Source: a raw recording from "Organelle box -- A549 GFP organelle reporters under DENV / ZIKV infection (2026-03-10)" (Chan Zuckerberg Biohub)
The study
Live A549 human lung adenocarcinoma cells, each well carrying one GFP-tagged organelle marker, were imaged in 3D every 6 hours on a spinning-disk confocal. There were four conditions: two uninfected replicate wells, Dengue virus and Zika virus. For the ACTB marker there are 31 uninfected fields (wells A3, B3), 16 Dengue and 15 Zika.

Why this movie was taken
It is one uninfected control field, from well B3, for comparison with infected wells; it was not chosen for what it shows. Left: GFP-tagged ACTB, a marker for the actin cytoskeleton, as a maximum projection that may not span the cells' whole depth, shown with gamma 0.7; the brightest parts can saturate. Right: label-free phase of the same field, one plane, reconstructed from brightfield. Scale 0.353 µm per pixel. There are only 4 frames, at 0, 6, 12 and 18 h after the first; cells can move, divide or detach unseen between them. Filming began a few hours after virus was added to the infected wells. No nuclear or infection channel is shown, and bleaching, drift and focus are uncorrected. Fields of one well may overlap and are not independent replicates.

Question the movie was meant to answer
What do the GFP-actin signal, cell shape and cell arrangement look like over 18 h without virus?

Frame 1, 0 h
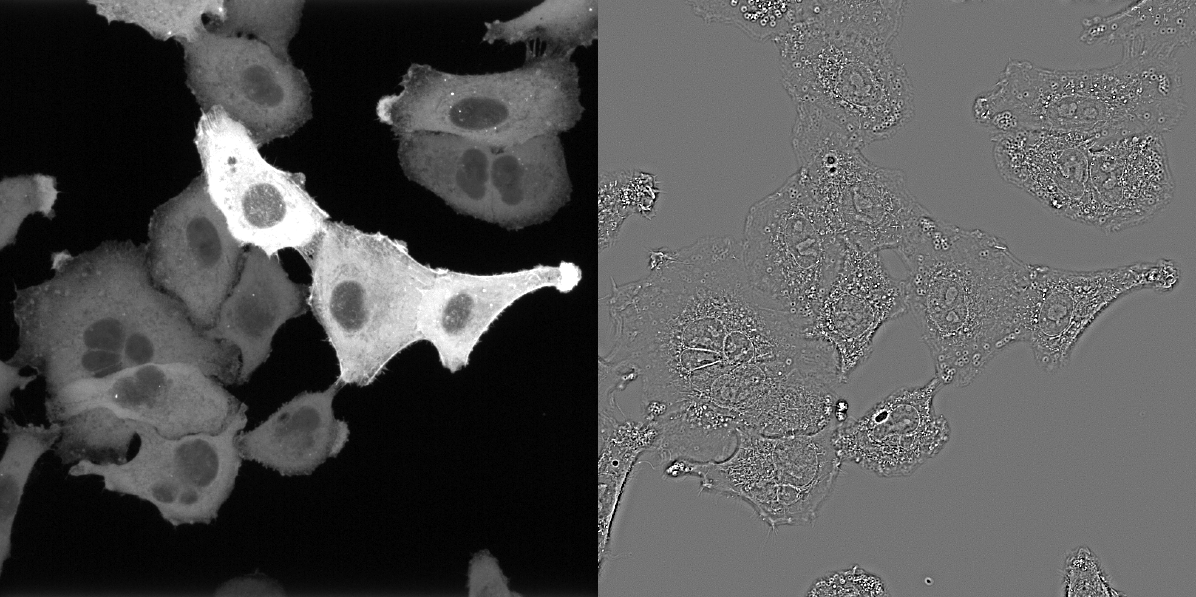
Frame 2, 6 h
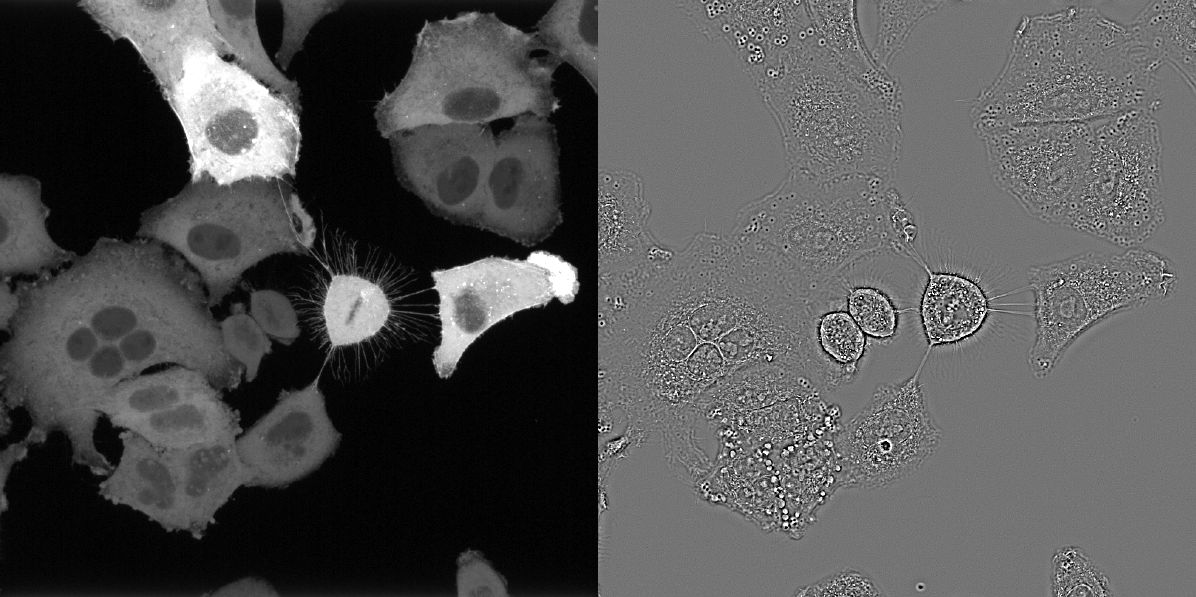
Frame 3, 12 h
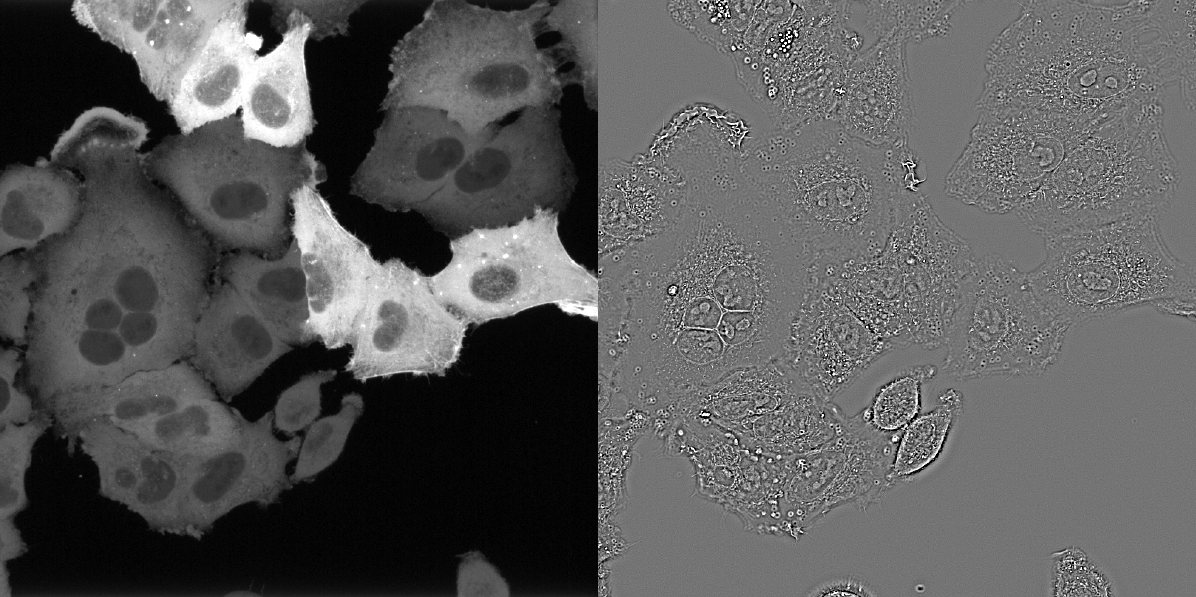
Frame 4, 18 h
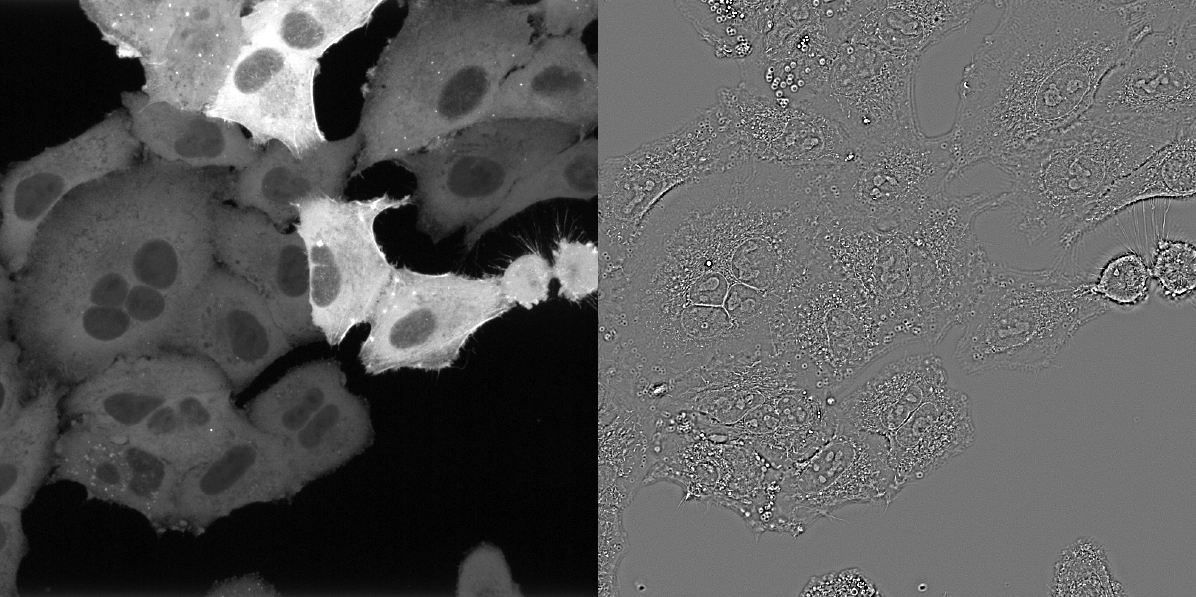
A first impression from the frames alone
A cluster of bright actin dots appears in only one of two probable sisters, the one with the abnormal nucleus. The frames show about twenty GFP-ACTB dots around the nuclei at 18 h, where there were almost none at 12 h. The probable sister, with a single smooth nucleus, shows no comparable cluster. The pair probably came from a mother with one large and two small nuclei. It is known that missegregated chromosomes can form extra nuclei and stress the cell, and that actin can coat endosomes, macropinosomes or damaged organelles. It is only a guess that uneven chromosome inheritance drives the dots. Aggregated tagged protein is the main alternative. The dots matter as a baseline because they could be mistaken for an infection effect.

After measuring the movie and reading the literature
Actin dots fill one of two likely sisters
In an uninfected lung cancer cell with an odd-shaped nucleus, about 20 to 30 small dots of tagged actin appeared within six hours while its likely sister had none, but other uninfected cells with ordinary round nuclei show such dots too, so the odd nucleus is not needed to explain them.

The tests that would settle the cause, a co-label for F-actin, endolysosomes or DNA, the z-stack and fast filming, cannot be run on this record. What follows is counts and shape.

A cell at the lower edge of the left island, with a lobed nucleus and a small extra nucleus, fills with small GFP-ACTB dots between 12 and 18 h. In this one pair, dots above 0.25 relative contrast rise from 4 to 31 and above 0.4 from 1 to 19, while the adjacent smooth-nucleus cell goes from 4 to 0. Saturation, repeated frames and changed sharpness do not explain it. A maximum projection that misses part of the cell depth could hide dots in the sister, which is unlikely for adjoining sharp cells but not excludable. Dots are near the resolution limit, so rings and solid spots look alike. The two cells are probably sisters (inferred: one cell at 0 h, two of equal GFP in its place at 6 h).

An abnormal nucleus is not needed. Uninfected cells with one nucleus and no extra nucleus, in both wells, hold up to 16 dots, though some of those nuclei are notched. In another uninfected field a probable sister pair shows the reverse: at 18 h the smooth-nucleus cell has 10 dots and the lobed one 6. At 18 h, 8 or more dots occurred in 6 of 35 fairly regular single-nucleus cells and 1 of 14 irregular ones, the target itself (hand-classified; p = 0.66); an automatic count with a lower cut of 5 gave 6 of 23 smooth and 1 of 12 irregular. Against this, pooling all four times gives a weak link between irregular nuclei and dots (155 observations, repeated cells, rho -0.22). A modest association therefore stays open.

The best reading is a sporadic build-up of actin-reporter puncta, varying from cell to cell. Whether they are tagged-protein aggregates or actin on vesicles is untested. Unequal inheritance of existing aggregates, known for aggresomes (PMC1750924), fits poorly because neither cell had a cluster at 6 or 12 h. Extra chromosomes do raise autophagic and lysosomal puncta (PMC8253785), the nearest known result, so the guess was reasonable. GFP is quenched in autolysosomes (PMC9385206), which makes acidic lysosomes a less likely site unless the tag is acid-resistant (inference).

The record does not mention such dots, and searches found no paper on them. What is left is a baseline: dots occur in all four uninfected fields examined, so dots alone should not be read as infection.

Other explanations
1. Uneven chromosome inheritance or a micronucleus contributes to the dots (about 10%). For: this pair; the weak pooled association; extra chromosomes raise LC3- and LAMP2-positive puncta in human cells (PMC8253785). Against: dots in smooth-nucleus cells, the reversed pair, and no association at 18 h. The mother, also abnormal, showed no cluster. No DNA marker. 2. Aggregates inherited unequally at division (about 5%). For: known for aggresomes (PMC1750924). Against: neither sister had a cluster at 6 or 12 h. 3. Uptake of debris or vesicles (about 5%). For: round phase-bright beads along the sister boundary from 6 to 18 h. Against: dots do not clearly overlie bright phase (131 against 116 +/- 9 at random places, about 1.6 SD), so inconclusive. 4. Projection or focus (about 5%). The projection may miss part of the cell depth, so dots in the sister could lie outside it and be unseen, or the 12 h dots could have been. Against: the two cells adjoin and are both sharp, and sharpness is steady. Not excludable without the z-stack.

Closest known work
Nearest opened: PMC8253785 (matching passages): trisomic human cells have more LC3 and LAMP2 puncta, with TFEB in the nucleus through cGAS-STING; same idea of chromosome imbalance raising puncta, but different markers, no sister comparison in the passages read, no actin. PMC1750924 (opened at matching passages): aggresomes go to one daughter at mitosis; same one-sister pattern, but polyglutamine inclusions present before division, whereas here the cluster appears between 6 and 12 h or more after the pair is first seen. PMC9385206 (opened at matching passages): GFP is quenched and degraded in autolysosomes; bears on where GFP dots can be, not on actin. PMC12006845 (abstract only): GFP-Actin expression makes nuclear rods in fly oogenesis; a tagged-actin artefact of another form and place. PMC6505630 (abstract only): micronuclear chromosomes missegregate again; relevant to the nuclear asymmetry only. Left as new: only a description of spontaneous GFP-ACTB dots in uninfected A549 reporter cells, for which no paper was found in these searches.

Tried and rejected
Unfiltered automated nuclear solidity against dot count (controls rho -0.24, Dengue rho -0.44, Zika -0.15): many objects were cell edges, gaps and saturated cells. Repeated with a stricter filter: the weak negative relation stays over all frames (controls rho -0.22; by field main +0.14, other2 -0.22, other3 -0.47, other4 -0.35; Dengue -0.29, p = 0.08; Zika +0.16, p = 0.59), and is absent at 18 h (-0.02). So it is reported as counter-evidence, not dismissed. Whole-frame spot counts: dominated by texture and edges. Dots against phase-bright granules: inconclusive. No infection effect is claimed: one field each was opened. Four listed movies were not opened because the limit of 5 was reached.

